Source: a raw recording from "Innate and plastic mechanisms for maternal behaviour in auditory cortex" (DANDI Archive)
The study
The authors image calcium in excitatory or inhibitory neurons of the auditory cortex of female mice while playing pure tones, recorded pup distress calls, or altered calls, in pup-naive virgins and in virgins co-housed with a mother and litter. They ask how much of the cortex's sensitivity to pup calls is innate and how experience with pups and oxytocin shape it.

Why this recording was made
It is one of many, from mouse EV38 (C57BL/6), a pup-experienced virgin female; left auditory cortex in vivo. Pitch-shifted versions of one pup call were played; the session name suggests call 71b, listed as a prototype, shifted by 3, 6 and 9 semitones (our reading). Sound times are not stored. One grey panel shows a calcium indicator (type not recorded) in excitatory neurons; a cell brightens as calcium rises with firing. The clip covers 59.14 s, about 0.26 s per frame, from raw frames 372-605 of 980. Each frame is a running mean of 3 (0.8 s), lightly smoothed, at fixed contrast, so brief events are blurred. Motion and bleaching are uncorrected; scale is not recorded. It was not chosen for its content and may be uneventful.

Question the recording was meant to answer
Do excitatory neurons change in brightness while pitch-shifted pup calls are played, and if so, which cells and when?

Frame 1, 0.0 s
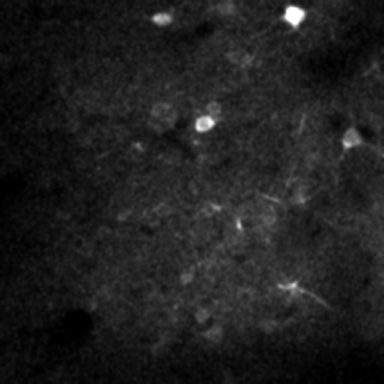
Excitatory neurons of the left auditory cortex are held here at what looks like low average activity, with a few cells standing out from a dim neuropil of dendrites and axons. These neurons receive sound-driven input from the thalamus and from one another, and local inhibition limits their firing. Each spike opens voltage-gated calcium channels, and the indicator binds the incoming calcium, so a burst should appear as a quick rise in brightness and a slower decay. The experiment asks whether shifting a pup call in pitch changes which cells respond, in a virgin whose cortex may have been retuned by living with pups, a change the study links to oxytocin.

Several somata are faint rings, as expected when indicator fills the cytoplasm but not the nucleus. One brighter cell also has a clear ring, and another has a triangular, pyramidal-like body with processes leaving its corners. The brightest soma is filled evenly, which could mean sustained firing, heavy expression or a nucleus that has taken up indicator; one frame cannot separate these. Short bright segments and a branched process are probably dendrites crossing the plane, and the round dark gap is probably a blood vessel. No response can be judged yet.

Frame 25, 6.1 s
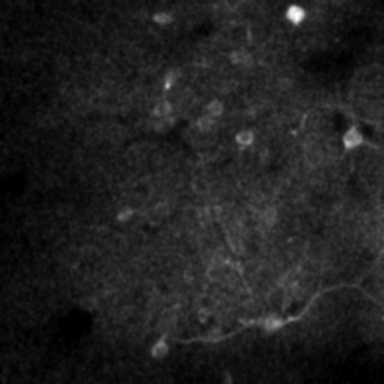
The network passes from the tail of one burst of activity, through a few seconds with only weak, brief events, into a new burst involving a partly different set of cells. The bright ringed cell near the middle loses most of its signal within about 1.5 s and the rest by about 5 s, as expected when firing stops and calcium is pumped out and released from the indicator. So the first frame, which I read as low activity, had caught transients already under way; the branched process and short segments also vanish within about 2 s. In the lull, a neuron beside the large vessel brightens near 2.3 s and a compact soma near 3.3 s, each weakly.

Between 5.1 and 6.1 s, the pyramidal-like cell, which had also faded, brightens again, and a previously invisible neuron appears as a clear ring. A long process lights up along its length on both sides of a soma-like swelling, probably dendrites filled with calcium by back-propagating spikes or a dendritic spike. This near-synchrony suggests shared input, perhaps a call, but spontaneous activity fits equally well without sound times. The brightest soma is not constant: from a clipped start it falls by about a quarter by 4.7 s and partly recovers by 5.6 s, so at least part of its signal follows calcium rather than heavy expression or a filled nucleus.

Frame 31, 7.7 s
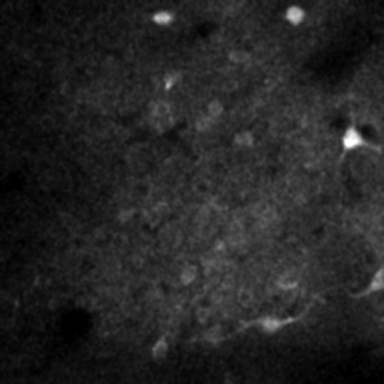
The burst that began near 6.1 s peaks and then recedes unevenly. The pyramidal-like neuron brightens strongly by 6.7 s, and its descending dendrites light up with it, probably because spikes back-propagate and open dendritic calcium channels. An oval soma near the top also brightens about threefold, while the ringed cell near the middle, already back near rest, hardly changes even though the soma touching it rises; recruitment is selective.

From about 7.2 s the fine dendrites dim, yet the pyramidal-like and oval somata stay bright. Thin processes can clear calcium faster than somata because they have more membrane per volume. The ring that appeared near 6.1 s is past its peak by 6.7 s and fades, and a soma with a process emerges at the right-hand edge, probably a neuron firing later.

A small change in focal depth might seem to explain the swap of thin processes for that soma. However, the dim rings of resting neurons and the vessel gaps keep their form here, so calcium rises and falls are the simpler reading, though not evidence of a call response.

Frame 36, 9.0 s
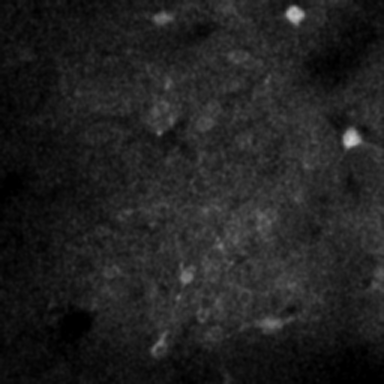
The neurons recruited near 6 s are mostly coming down from their calcium rise while the neuropil as a whole brightens briefly. The pyramidal-like soma and the oval soma dim step by step, and the long dendrites of the spindle-shaped neuron fade almost to its cell body. This fits firing that has slowed or stopped, with pumps and exchangers clearing calcium. The round, evenly filled soma beside the oval one also dims until 8.7 s, then turns up again.

The diffuse signal from dendrites and axons peaks near 8.0 s, more than a fifth above its level before the burst, then falls by 9.0 s. A spot in the central neuropil rises with it, peaks around 8.2-8.4 s and nearly disappears. It is probably a brief calcium event in a bouton or a dendrite cut across by the plane. Many thin processes active together suggest a shared input, perhaps a sound.

From 8.7 s, two neurons near the large vessel show sharper outlines and short processes, one as a ring. They are probably starting to fire. The right-edge soma and its process fade over the same period, as a short calcium transient would.

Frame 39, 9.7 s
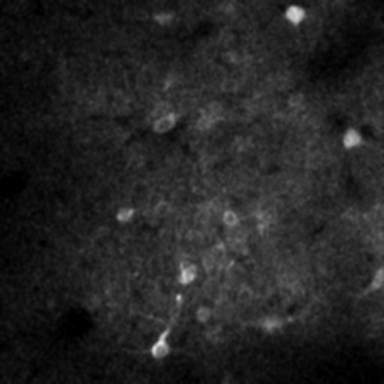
A new group of excitatory neurons is recruited while the earlier group keeps quieting. The neuron nearest the large vessel brightens at every step from 9.0 s. By 9.5-9.7 s its thick ascending dendrite, a side branch and faint fine processes at its base are visible, as expected if a spike burst back-propagates and opens dendritic calcium channels. The soma above it rises more modestly, and a bead between them, probably on the ascending dendrite, brightens too.

A compact soma farther out emerges at 9.5 s and brightens by 9.7 s. Two ringed somata then appear abruptly at 9.7 s as the right-edge soma and its process return. Shared input, possibly a call, could recruit them together. The pyramidal-like cell's fine process is lost in the same step, but its soma is steadily clearing calcium and resting rings nearby are unchanged, so a change of depth is not needed to explain the new group. The oval and spindle-shaped neurons continue to dim.

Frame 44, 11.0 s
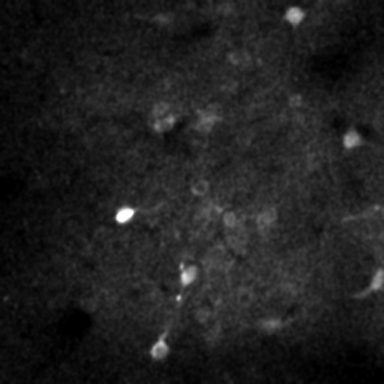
The compact neuron that began to rise at 9.5 s now fires by far the strongest burst so far. Its soma climbs steeply from 9.7 to 10.2 s and then stays bright to 11.0 s, while a thin dendrite leading toward the centre becomes faintly visible by 10.8 s. The soma keeps its place and outline, so a focal shift cannot easily explain such a rise. Calcium entry is probably outpacing clearance, or the indicator is decaying slowly; the clipped signal hides the true peak.

Other neurons join only briefly. The two ringed somata from 9.7 s and a branched cell with a descending process, beside the middle ringed cell, strengthen around 10.0-10.2 s, then fade. The neuropil peaks and dims with them, suggesting a shared wave of input that ends, perhaps a call. The neuron by the large vessel quiets, losing much of its dendritic signal before its soma.

By 11.0 s the upper ringed soma is almost back to its resting level, which is why its outline breaks up, while another faint ring and a process near the right edge have appeared, probably weak activity in further cells.

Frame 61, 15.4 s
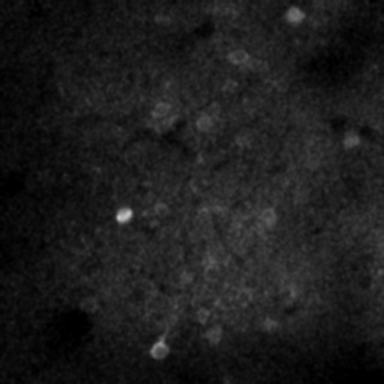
Most of the recruited excitatory neurons return toward rest as calcium is cleared, each at its own pace. The compact neuron stays clipped until about 13.5 s, then dims through 15.4 s while keeping its place, and its thin dendrite is lost early. This supports a real transient, with a plateau from prolonged firing, indicator near saturation, or both. The soma above the vessel neuron fades almost completely, and the right-edge soma and its process are gone by 13.8 s.

The vessel neuron dims until about 14 s, then its ring and ascending dendrite brighten again, about doubling by 15.1-15.4 s. It probably fired again, more weakly, since the resting rings around it stay the same. Its dendrite returns without the bead, which had faded with the soma above, so the bead probably belonged to that soma's process rather than to the ascending dendrite.

A small ringed neuron appears briefly around 13.3-13.8 s, but no wave of recruitment like that near 10 s follows.

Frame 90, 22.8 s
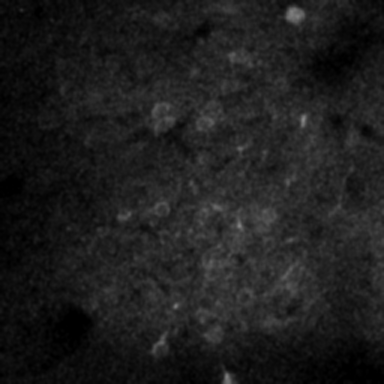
The excitatory neurons fire in separate, staggered bursts here, while the neuropil brightens once across the field. An oval soma near the top, barely visible at 15.4 s, is very bright by 16.6 s and then fades through 21.5 s, as expected for a short burst followed by calcium clearance. The compact neuron falls until about 18.4 s, brightens to a second, weaker peak near 19.5 s, then dims to a faint partial outline by 22.8 s.

The diffuse neuropil signal rises by about a fifth, peaking at 18.4 s and ending within 2 s. It comes about 10 s after the neuropil peak near 8 s and has a similar spatial pattern, although few somata join. Dendrites and axons carrying shared, mostly subthreshold input could do this, and a repeated sound is a plausible trigger.

The vessel neuron quiets by 17.9 s. The soma above it and the bead between them light up together near 19 s without it, again linking that bead to the upper soma. A second bead, slightly nearer the vessel neuron, flashes at 21.5-22 s with both somata dim, so it is a separate site, perhaps a bouton or another dendrite.

By 22.8 s short dendritic segments appear and the vessel neuron and its dendrite return weakly, probably small calcium events.

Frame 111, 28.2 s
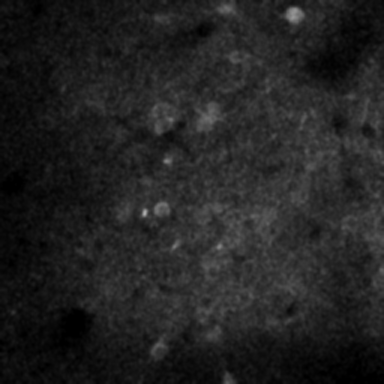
A second shared wave of firing recruits several excitatory neurons almost together, then ends. Between 22.8 and 23.6 s, a small neuron left of centre goes from a faint ring to one of the brightest cells in the field. Two adjoining somata above it light up with radiating dendrites, probably from back-propagating spikes, and a cell at the top edge brightens with its processes. The small neuron was already outlined in place, so a focal shift cannot easily explain its rise. Common input, perhaps a call, or a spontaneous population event would fit; the wave falls midway between neuropil peaks about 10 s apart, which favours spontaneous activity if those peaks follow sounds.

Clearance follows: most dendritic signal is lost by 24.6 s, while the somata fade over 2-3 s. The small neuron's dark centre fills in as it dims, perhaps because calcium reaches nuclear indicator late. The round soma at the top fires on its own, more than doubling by about 26 s.

The vessel neuron stays faint during the wave and returns by 26.4-27.1 s, so it was probably not recruited. Small bright spots at 27.1-28.2 s are probably calcium events in dendrites or boutons.

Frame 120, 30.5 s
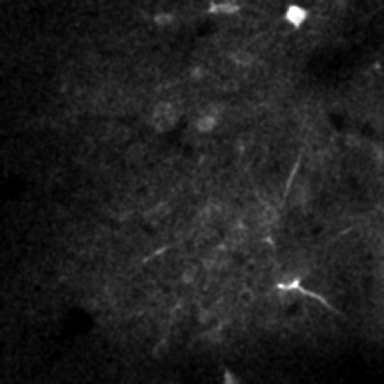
The excitatory network passes from the tail of the last wave through another field-wide neuropil rise into strong firing at a few sites. The diffuse signal peaks at 28.7 s, about a fifth above its earlier level, roughly 10 s after the peak at 18.4 s and 20 s after that near 8 s. A spot in the central neuropil, at the same place as the one near 8.2 s, brightens with it. Such regular return is hard to explain as spontaneous activity and probably reflects a repeated sound, though the sound times are not stored. The small ringed neuron and the vessel neuron keep fading meanwhile.

From 29.7 s a branched process with a long arm emerges near the lower right and is clipped by 30.2 s. A straight, probably dendritic, process lights up above it, and the round, evenly filled soma at the top jumps from low to clipped within about 1 s. Spikes spreading into dendrites, or a local dendritic spike, could load them this fast.

The background darkens after the neuropil rise ends, which lets a small ring and fine processes stand out. Resting rings keep their form, so movement of the tissue is not needed; the top soma's apparent change from round to angular accompanies clipping and filling of its processes. A call-driven response of these late cells remains unproven.

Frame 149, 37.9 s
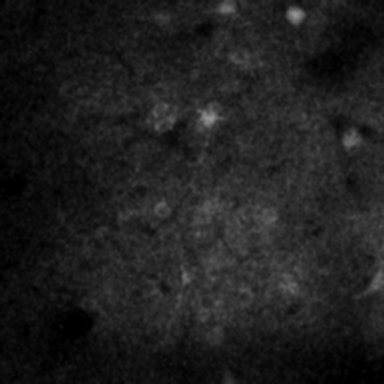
The network fires another shared burst at about 35.3 s, and it appears to recruit the group that took part near 23.6 s. The small ringed neuron left of centre, the two adjoining somata above it and the top-edge cell all brighten between 34.3 and 35.3 s. Dendrites radiate from the right-hand soma of the pair, probably loaded by back-propagating spikes. Their return together suggests common input or recurrent coupling; spontaneous reactivation fits better than a sound response, because the burst comes about 7 s after the last neuropil rise whereas the earlier one came about 5 s after. Most dendritic signal is gone by 36.6 s, while the radiating soma fades more slowly.

Before this, a soma beside the right-hand vessel switches on between about 32.3 and 33.0 s, then decays through 37.9 s, like a separate burst. The round top soma also declines steadily.

The branched process dims, brightens again at 34.3 s together with the straight process, then fades over about 2 s. Their joint rises at about 30.5 and 34.3 s suggest that both are dendrites of one neuron, or of neurons firing together, rather than two structures brought into focus.

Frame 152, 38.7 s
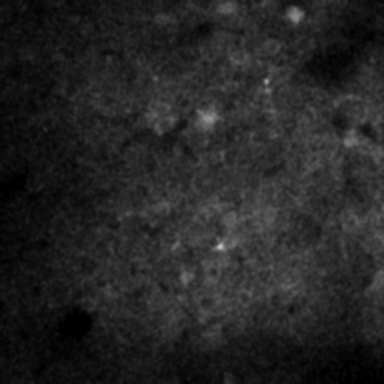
The neuropil brightens across the field for a fourth time while the neurons from the 35.3 s burst continue to clear calcium. The diffuse signal begins to climb at about 38.0 s and is more than a fifth above its earlier level by 38.7 s, again about 10 s after the last such rise. This regular return, with few somata firing strongly, probably reflects repeated sound-driven input to local dendrites and axons, although a sound-evoked arousal response could contribute.

A compact spot in the central neuropil, the same site that lit up with the rises near 8 and 28.7 s, brightens at each step from 38.1 s. Two beads light up nearer the top, with fainter spots trailing below them, probably along one varicose axon or dendrite. Local calcium entry would explain both sites.

The small ringed neuron keeps its outline until 38.1 s, then sinks to a faint patch by 38.7 s, and the right-edge soma loses its process, as expected from clearance against a brighter background. The radiating soma and the soma beside the right-hand vessel also dim. No shared somatic burst appears, so the response here is mainly in fine processes.

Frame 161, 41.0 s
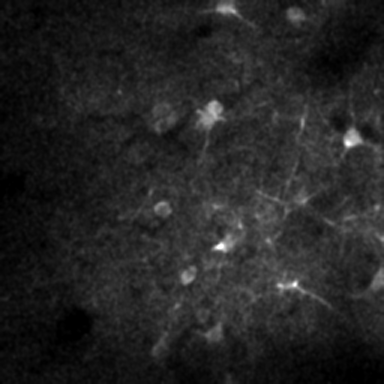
The excitatory network enters another shared rise, bringing back much of the group active near 23.6 and 35.3 s. From about 40.0 s the radiating soma, a ringed neighbour touching it and the top-edge cell brighten, and the small ringed neuron left of centre follows by 40.5 s. The soma beside the right-hand vessel surges last: it stays faint in place until about 40.0 s, then is very bright with fine processes by 41.0 s, so a second burst is likely.

The spot that rose with the neuropil grows into the bright, pointed end of a dimmer cell body, so it is probably the base of a dendrite on a central neuron. That neuron is one of the brightest in the field at 39-41 s and outlasts the neuropil rise, which peaks near 38.9 s.

As the neuropil falls from its peak, crossing dendrites stand out, and the branched process and straight process brighten together once more, as they did near 30 s. The second bead above the vessel neuron, the one seen near 22 s, flashes at about 40.0 s and is gone by 41.0 s while the vessel neuron stays dim, probably a local calcium event in a bouton or dendrite.

The central neuron's rise keeps time with the repeated neuropil rises, but the group burst does not, so only the former points to a sound.

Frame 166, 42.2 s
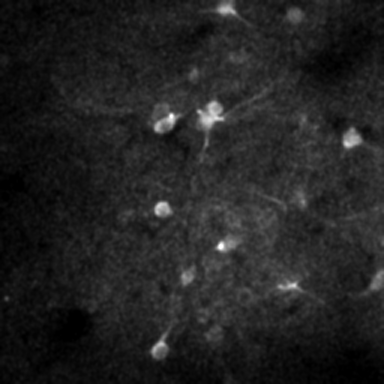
The shared rise develops in two steps, and the second is the stronger group burst. After a first peak near 40.7 s, the small ringed neuron left of centre and the radiating soma's descending dendrite weaken until 41.5 s, then both climb to 42.2 s, when a long oblique dendrite also appears. To the left of the radiating soma, a neuron lights up only in the second step: a bright spot shows at its edge by 41.5 s, before its cell body fills. The spot may be calcium entering the base of a dendrite. Common input or recurrent excitation could unite these cells.

The vessel neuron is on its own schedule, gaining a clear ring and ascending dendrite from 41.2 s. The central pointed neuron remains bright. Meanwhile the soma beside the right-hand vessel clears calcium and loses its processes, and the branched process, straight process and triangular low cell fade, as thin processes do when firing stops.

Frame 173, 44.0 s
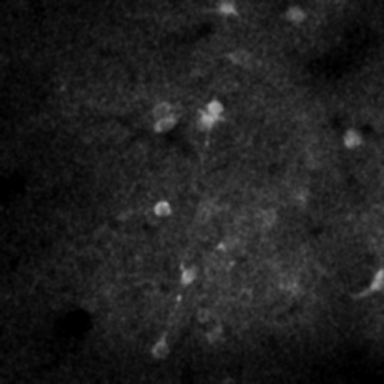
The group burst is over, and its neurons are clearing calcium at different rates. The radiating soma's long oblique dendrite is nearly gone by 43.0 s and its descending dendrite thins to a faint trace by 44.0 s, while the soma itself stays fairly bright. The neuron to its left loses the bright spot at its edge sooner than its body. The small ringed neuron declines more slowly and keeps its outline, and the central pointed neuron falls below half its peak. Fast loss from thin processes fits their large membrane area per volume.

By 43.5 s the soma above the vessel neuron brightens slightly, with a short upper process and the first bead below it, while the vessel neuron and its dendrite fade. The bead's return with this soma again favours its belonging to that cell.

The right-edge soma and its process also strengthen, in step with the soma above the vessel neuron, as the branched process fades. These two somata rose together near 10 s as well, so weak shared firing is more likely than a change of depth. No new shared wave follows.

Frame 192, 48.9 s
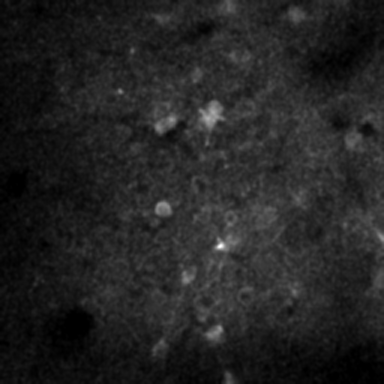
The excitatory neurons fire in two successive groups, and the second is again the small ringed neuron left of centre, the radiating soma and the neuron to its left. These three keep clearing calcium until 46.6 s, when a triangular neuron near the vessel neuron has surged, with an ascending dendrite, and a soma near the top has lit up. The triangular cell was already faint in place, so a burst with back-propagating spikes is likely. The familiar trio is bright by 47.4 s and declining by 48.1 s, as the triangular cell also fades. Such regrouping suggests recurrent coupling or repeated common input; it comes just before the next neuropil rise, so it is not driven by whatever causes that rise.

The second bead, the one that flashed near 22 and 40 s, flashes again at 45.6 s while the soma above the vessel neuron dims. It is again independent of that soma, which suits a local event in another process.

From about 48.4 s the neuropil brightens across the field again, about 10 s after the rise near 38.3 s. The central pointed neuron's bright end, faint at 44.0 s, is intense by 48.9 s, and a small ring beside it emerges. This neuron has now joined four of the five neuropil rises clearly, so it is the best candidate for a sound-driven cell.

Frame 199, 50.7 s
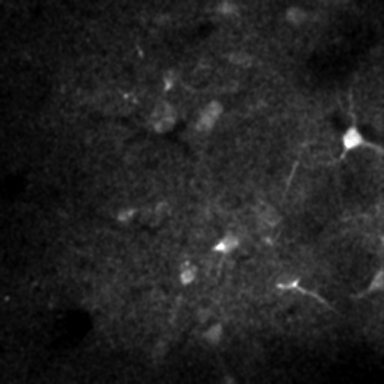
The excitatory neuron beside the right-hand vessel fires another strong burst while the familiar trio goes quiet. Its soma stays faint in place until 49.7 s, is bright by 50.2 s and clips by 50.7-50.9 s. Processes leaving its corners light up with it, as expected if back-propagating spikes open dendritic calcium channels.

The branched process and straight process brighten from 50.2-50.4 s, as near 41 s, while the small ringed neuron and the radiating soma with its dendrites fade as they clear calcium; the triangular low cell is still dimming from its earlier burst. The soma beside the vessel rose with these processes near 41 s but kept decaying when they returned at 34.3 s, so they are often but not always active together.

The central neuron stays near its highest level as the neuropil passes its peak at about 49.4 s, with its pointed end brighter than its body and a thin process descending from it. Prolonged firing or slow indicator decay could hold it there. Its timing ties it to the neuropil rise, whereas one burst from the vessel-side neuron does not establish a call response.

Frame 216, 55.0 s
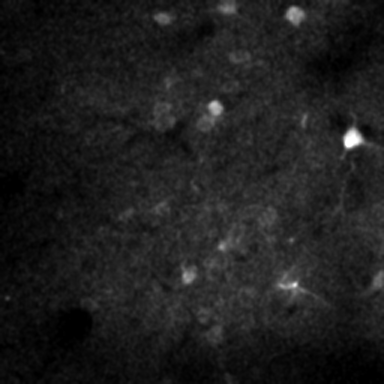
Excitatory neurons fire one after another here, with no shared wave. The neuron beside the right-hand vessel remains clipped throughout while its processes gradually weaken. Its soma has now stayed bright for about 5 s, much longer than after its burst near 41 s, so prolonged firing, indicator saturation or both are likely. The compact neuron, silent since about 22 s, gives a weak, brief transient near 51 s. Near the top, an oval soma is bright by 51.5-52.2 s, a round soma farther right jumps between 52.7 and 53.5 s, and the upper of two touching somata peaks at 54.3 s. Each then begins to fade, which fits staggered bursts and clearance; spontaneous firing could drive them, and none coincides with a neuropil rise.

The branched process is at its brightest near 52 s, when a star of short branches shows, and it outlasts the straight process, which vanishes by about 52.5 s. Its branches may be dendrites converging on a soma just out of focus, with thinner parts clearing first, though a non-neuronal, astrocyte-like cell cannot be excluded. The pointed central cell dims steadily. The second bead, below a neighbouring soma, flares at 52.7-53.5 s, perhaps local dendritic calcium.

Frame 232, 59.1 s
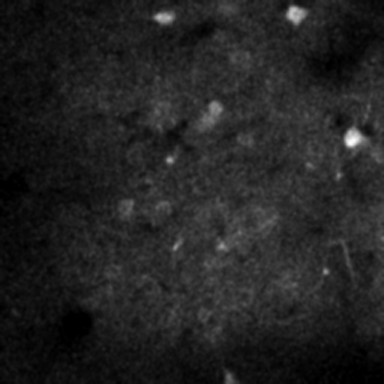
The excitatory network fires another group burst, then quiets before a last neuropil rise. By 55.8 s the upper of the two touching somata surges to clipping and its dendrites light up in several directions, probably loaded by back-propagating spikes; it is one of the pair active in earlier group bursts. The small ringed neuron left of centre rises with it, dips at 56.3 s and brightens again at 57.1 s, suggesting two volleys. A neuron to the right of the pair joins only in the second, going from a faint ring to a bright body with a short process. Dendritic signal is mostly gone by 57.9 s, while the somata clear more slowly.

The neuron beside the right-hand vessel dips near 55.8 s, recovers by 57.3 s and then dims slightly, still bright about 9 s after its burst began; the recovery points to renewed firing. Two somata at the top brighten together at about 58.5 s.

From about 58.5 s the neuropil brightens again, 10 s after the rise near 48.5 s. Scattered spots return with it at the sites that lit up at 28.7 s, including the central one, and another fine process appears at the right. Group bursts near 23.6, 35.3, 42.2, 47.4 and 55.8 s are irregular and ignore this cycle, which suggests recurrent coupling or other common input, whereas the neuropil rises probably mark repeated sounds.

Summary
Excitatory cortical neurons spike when thalamic and recurrent input overcomes local inhibition. Spikes admit calcium, which brightens the indicator, and clearance then dims it, usually sooner in thin dendrites than in somata. Two kinds of activity appear here. First, individual neurons and small groups fired irregularly. The ringed middle cell faded over the first 5 s, the compact neuron burst strongly from 9.5 s and stayed clipped until 13.5 s, and an oval soma fired at 16.6 s. A recurring group around the radiating soma, usually with the small ringed neuron, fired near 23.6, 35.3, 40.7, 42.4, 47.4 and 55.8 s; some members had joined at 10.2 s. The early pyramidal-like cell is the neuron beside the right-hand vessel, active near 6.9, 33, 41 and 50-58 s.

Second, the neuropil brightened by about a fifth to a quarter at 8.0, 18.4, 28.7, 38.9 and 49.4 s, and was rising again at 59 s: every 10.2 s.

The imaging plane appears stable. Resting cells and vessel gaps look the same whichever processes are lit, sideways drift is under about 1 pixel, and most events rise faster than they fall. A very small axial movement cannot be excluded.

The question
Partly. Sound times are missing, but the 10.2 s neuropil cycle probably follows the playback. It lasts 40 frames, and every recording in this set is 20 frames longer than a multiple of 40, as if trials were that long. Three of four recordings from other mice have their largest average neuropil signal at the same point in this frame count, though none repeats as clearly. The best candidate responding cell is the pointed central neuron, which brightened clearly on four of five complete cycles; a small ring beside it rose modestly on all five. Most bright bursts, including those of the recurring group, fell at varying points in the cycle and were probably spontaneous. Variable participation is expected: in auditory cortex, repeats of one sound recruit differing ensembles (PMC12685297). Which call was played on each cycle is unknown, so pitch preference cannot be judged, and movement or arousal evoked by sound could contribute.

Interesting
1. The neuropil responded on each cycle while few somata did. Fine processes of excitatory cells may carry widespread sound-driven input that rarely makes somata fire. I am fairly confident of the rhythm, less of its cause. Stored trigger times and silent trials would test it.

2. The small ringed neuron, radiating soma and neighbours repeatedly brightened together. Another recording of the same field in this mouse shows the touching pair and the left-hand neuron correlated again (about 0.55-0.65), and the small ringed neuron more weakly. They could be a recurrently coupled ensemble. Single-cell optogenetic stimulation would test this.

3. Two beads lie above the vessel neuron. The first follows the soma above it, in both recordings (correlations about 0.7), and probably belongs to it. The second flashed alone near 22, 40, 45.6 and 53 s, so it may be a bouton or dendrite of another cell. Volumetric imaging would trace it.

